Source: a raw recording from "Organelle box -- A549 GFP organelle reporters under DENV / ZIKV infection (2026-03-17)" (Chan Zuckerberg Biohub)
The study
Live A549 human lung adenocarcinoma cells, each well carrying one GFP-tagged organelle marker, were imaged in 3D every 6 h on a spinning-disk confocal, either uninfected or infected with Dengue or Zika virus. With this marker, the listed conditions are uninfected (17 fields, wells A4 and B4) and Dengue (9 fields, well C4).

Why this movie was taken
It is one uninfected control field from well A4, part of a systematic collection for comparing organelle reporters with and without virus; it was not chosen for what it shows. Left: GFP-tagged SLC3A2, a plasma membrane marker, as a maximum projection that may not span the full cell depth (gamma 0.7; bright parts can saturate). Right: label-free phase reconstructed from brightfield, one plane. Five frames, at 0, 6, 12, 18 and 24 h after the first; 0.353 µm per pixel. Cells can move, divide or detach unseen between frames. Contrast is fixed; bleaching, drift and focus are uncorrected. No channel reports infection, and fields of one well may overlap and are not independent replicates.

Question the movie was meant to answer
Without virus, what do cell number, shape, position and the SLC3A2 signal do over 24 h, as a baseline for the infected wells?

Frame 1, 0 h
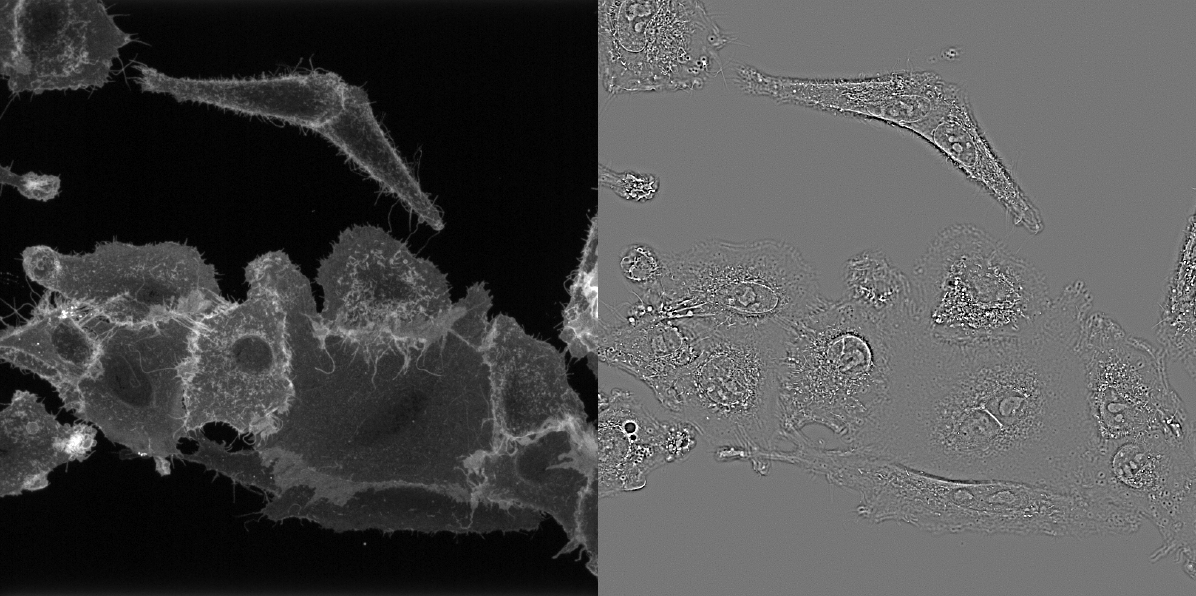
These A549 cells are adherent lung carcinoma cells that spread, crawl and divide on the substrate. Their tagged protein, SLC3A2 (CD98 heavy chain), spans the plasma membrane; in other work it pairs with light chains such as LAT1 to exchange amino acids and associates with β1 integrins, linking nutrient supply to adhesion. Here it mainly outlines the cell surface, so its signal reports both protein abundance and how much membrane is folded or stacked in the projection. Without virus, the series asks how much cells grow, move and remodel this surface in 24 h.

At the start the culture is subconfluent, with a contacting, partly overlapping patch beside open substrate and two elongated cells joined end to end, possibly sisters. SLC3A2 marks filopodia, fine surface ridges and fibres, and is strongest where neighbours interdigitate and membranes pile up. Nuclei appear as dark ovals, consistent with a surface protein, while fine puncta could be endosomes or short microvilli. One very broad, thinly spread cell is dim, probably because its membrane is smooth, though lower expression is possible; phase suggests it may hold two nuclei. Most cells are flat with visible interphase nuclei and none is clearly in mitosis, so the population looks attached and viable.

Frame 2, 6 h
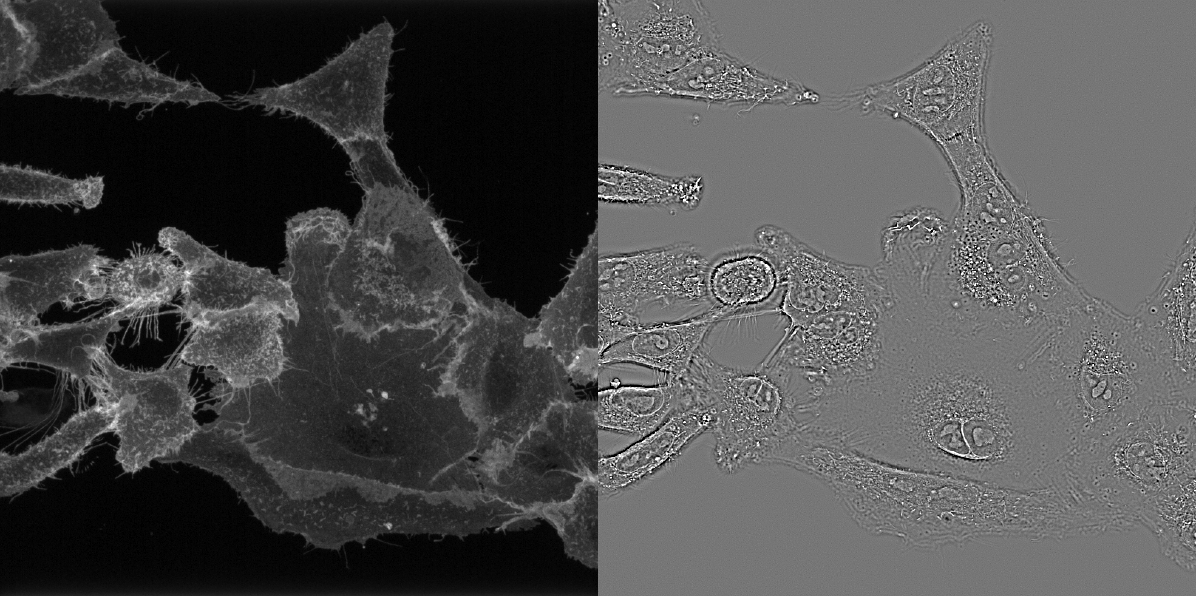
The patch is loosening and rearranging: neighbours have pulled partly apart, opening a gap where cells were contiguous, while long SLC3A2-lined threads still join them. Such parallel, taut threads are probably retraction fibres or stretched adhesions left as actomyosin contracts. One cell beside the gap has rounded, with a phase halo, dense surface folds or microvilli and radiating fibres; it may be approaching or leaving mitosis, but weakened adhesion is also possible. Two smaller cells now occupy roughly the place of one larger cell, perhaps daughters of an unseen division, though migration over 6 h could do the same.

The elongated pair has apparently shifted, one cell becoming triangular and the other stretching into contact with the patch. The broad cell stays spread, and its two nuclei are now clear. New bright SLC3A2 spots near them could be endosomes or lysosomes, or folded surface membrane, which a projection cannot separate.

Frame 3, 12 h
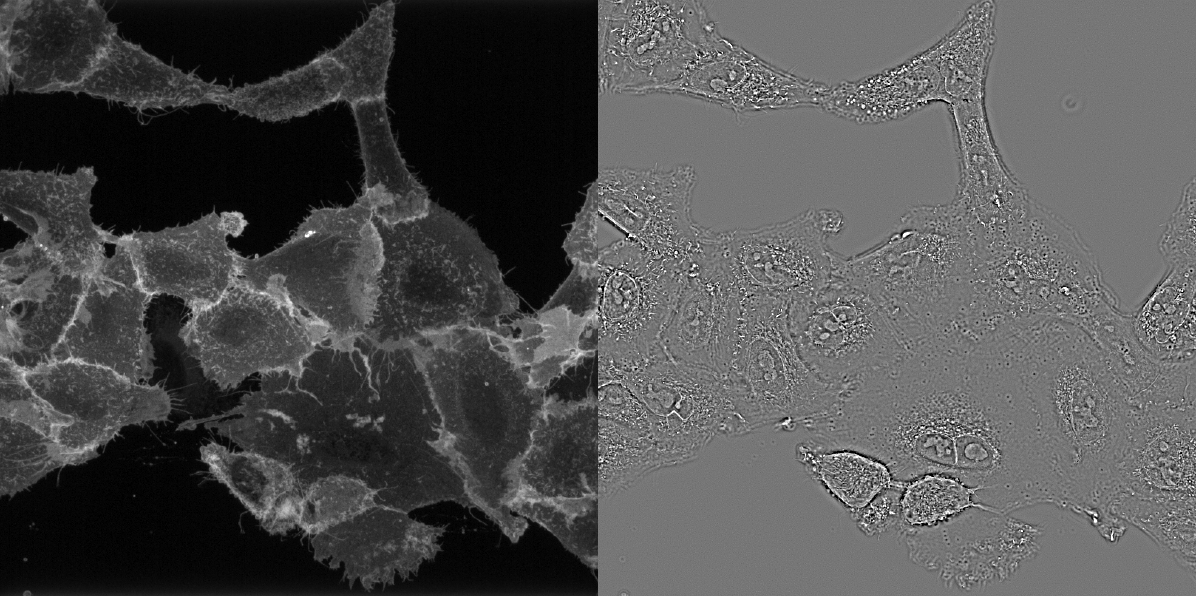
The patch has closed up again: neighbours that were pulling apart at 6 h have respread into broad, flat cells, and SLC3A2 now marks continuous seams where their membranes abut or overlap. The taut threads are mostly gone, so the earlier loosening was probably a reversible turn of contraction and crawling rather than lasting loss of adhesion. No rounded cell remains beside the former gap; it has probably respread, but whether it divided first is not shown. A very dim cell with one nucleus visible in phase now fills much of the gap, probably the faint one seen nearby at 6 h, which points to low reporter expression. Fine SLC3A2-positive traces on bare substrate are probably retraction fibres left by moving cells.

Two places suggest unseen division. The triangular cell in the upper chain has been replaced by two cells with abutting nuclei and an SLC3A2 seam between them, and the chain now touches the cell opposite. Below the broad binucleate cell, the long spread cell has given way to two compact, phase-bright cells of similar size, each about 23 by 18 µm, joined by a thin strand and lying over a flat, ruffled lamella with no visible nucleus. Daughters fit both pairs best, though retraction or arrival of other cells is possible. The broad cell keeps both nuclei, and its bright SLC3A2 patches are larger.

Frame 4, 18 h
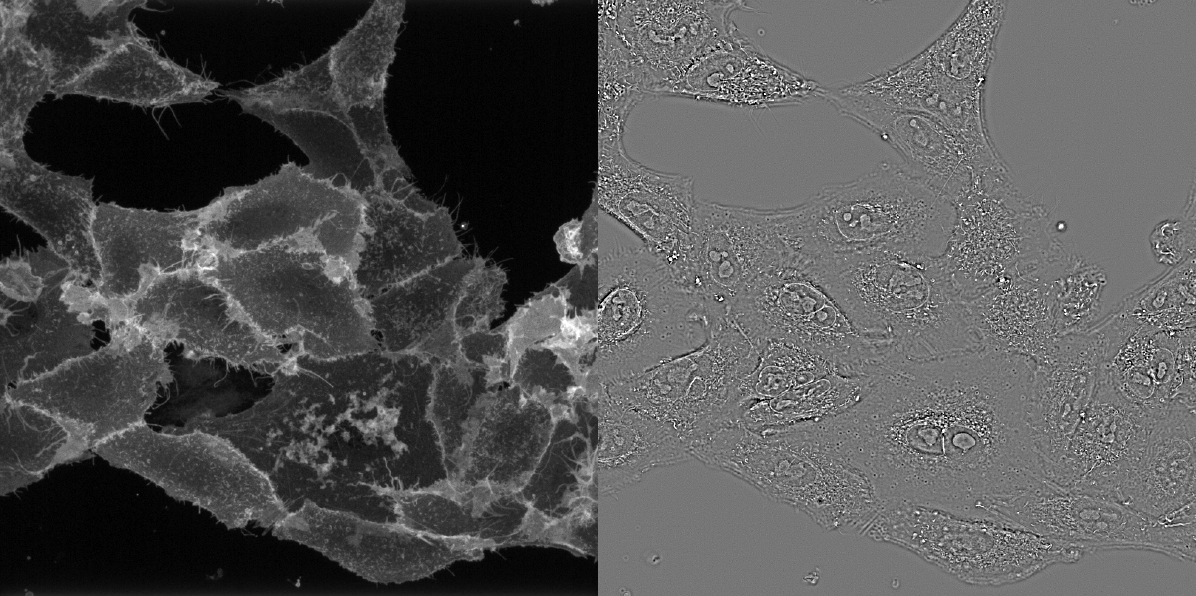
The patch is consolidating into a more continuous sheet, as A549 cells spread into free space and lengthen their contacts. The two compact cells below the broad binucleate cell are gone, and flat, elongated cells now line its lower margin. The compact pair has probably respread there, as daughters do after division, though replacement by migrating neighbours is possible. SLC3A2 is strongest at seams and where several cells meet, in overlapping ruffles and filopodia, so much of this signal probably reflects stacked membrane rather than more protein per cell.

Where one very dim cell with one visible nucleus lay at 12 h, two dim profiles now sit side by side, and phase shows at least two crowded nuclei. Such low reporter expression is rare in this field, so they are probably sisters from a division since 12 h; a second dim cell hidden under neighbours is the alternative.

The broad cell's SLC3A2 patches have grown into lacy clusters around and partly over its two nuclei, the largest joined across about 500 µm². Growing endolysosomes, folds of the upper surface or a neighbour's overlying membrane could explain them, and any of these arises here without virus. Near the far margin, a small rounded cell or fragment with strong signal sits beside brightly folded membrane; whether it is dividing, loosening or dying is unresolved.

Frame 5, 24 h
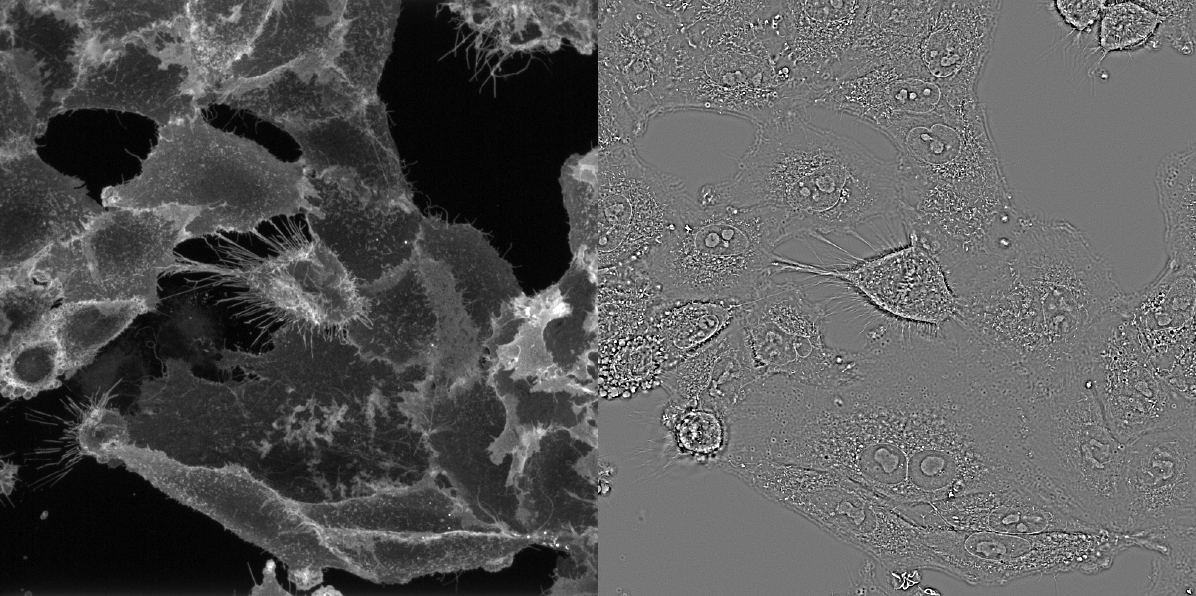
The sheet is spreading and contracting at once: cells along its upper side have extended and joined across open substrate, splitting the large opening into two smaller holes, while one cell inside the patch has pulled inward. That cell is now compact and phase-bright, with dense SLC3A2-rich surface folds and many fibres running back toward its former neighbours. These are probably retraction fibres, still anchored as actomyosin shrinks the cell body. It shows no nuclear outline, and a dense central band about 10 µm long could be chromosomes gathering for mitosis, though one phase plane cannot confirm this. Its retraction has widened the gap, where the two dim cells have moved apart, each with its own nucleus, supporting their reading as separate, probably sister cells.

A second cell has rounded at the lower left margin, also with radiating fibres; mitosis and loss of adhesion are both possible. Further compact, fibre-bearing cells have entered at the upper right corner. A cell at the left margin is edged with small SLC3A2-lined rings, probably blebs. The binucleate cell stays spread, but its largest lacy cluster has broken into separate patches lying mostly off the nuclei, with little loss of total area, so this membrane is being rearranged rather than clearly lost. Rounding, retraction and such rings therefore belong to the uninfected baseline and cannot by themselves signal virus.

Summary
SLC3A2 sits in the plasma membrane of these A549 cells and, in other work, links amino acid transport to integrin adhesion. Here its signal mainly traces the cell surface as cells crawl, contract and respread. At 0 h, a loose patch lay beside open substrate and an elongated, end-to-end pair. By 6 h, neighbours had pulled apart across SLC3A2-lined threads, and one cell had rounded. By 12 h, most had respread into contact, two seamed cells had replaced one in the upper chain, and a matched compact pair had appeared below the broad binucleate cell. By 18 h, flat cells lined that margin, two very dim cells lay where one had been, and lacy SLC3A2 clusters covered part of the binucleate cell. By 24 h, the sheet had joined across its upper opening, while one interior cell had contracted onto many fibres and a marginal cell had rounded. The clusters had broken into patches. Actomyosin contraction balanced by adhesion and protrusion probably drives these changes, but neither was measured. Several divisions probably happened between frames; none was seen to finish, though the contracted 24 h cell may be in mitosis.

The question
Partly. Cells cover about half the field at 0 h and three-quarters at 24 h, and visible nuclei and rounded cells roughly double, from about 14 to about 28. Division probably contributes, but its share cannot be separated from migration into the field. Three other uninfected fields also fill in. Shape and position change strongly: neighbours separate at 6 h, respread by 12 h, and form a broader sheet at 18 and 24 h, with renewed local rounding at 24 h. SLC3A2 remains at the surface and is strongest at seams, ruffles and folds. Mean signal over covered area dips about 10% at 6 h and ends about 12% above its start. The other three uninfected fields, and one Dengue field, also dip and then rise, so density or acquisition may explain it; protein per cell is unresolved because membrane overlap, incomplete depth, saturation and uncorrected bleaching affect brightness. Rounding, retraction fibres and clusters can occur without virus. Compact or rounded cells also appear in those other uninfected fields, but their frequency needs the whole set.

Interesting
1. The broad cell keeps two nuclei throughout, with no SLC3A2 seam between them at 0 h. It is probably binucleate (fairly sure), from failed cytokinesis or fusion. DNA and membrane stains would confirm this; tracking from earlier, with mixed-colour cells, would separate the origins.

2. Its SLC3A2 patches first appear at 6 h, expand into joined lacy clusters at 18 h and split into patches of similar total area by 24 h. This could mean surface folding, endolysosomal traffic or an overlying neighbour's membrane (origin uncertain). Z-sections, LAMP1 or EEA1 labelling, and surface-only antibody staining before permeabilisation would distinguish them.

3. Compact cells at 6 and 24 h keep many SLC3A2-lined fibres, and the 6 h cell is no longer rounded at 12 h. In other cells, daughters respread along such fibres after mitosis [PMC7614879], but interphase cells losing adhesion also leave them [PMC10165398], so the fibres alone do not identify a dividing cell. They could guide respreading here (speculative: the fibres are clear, but the cell's identity across frames is not). Imaging every few minutes with DNA and β1 integrin markers, plus myosin inhibition or fibre cutting, would test this.

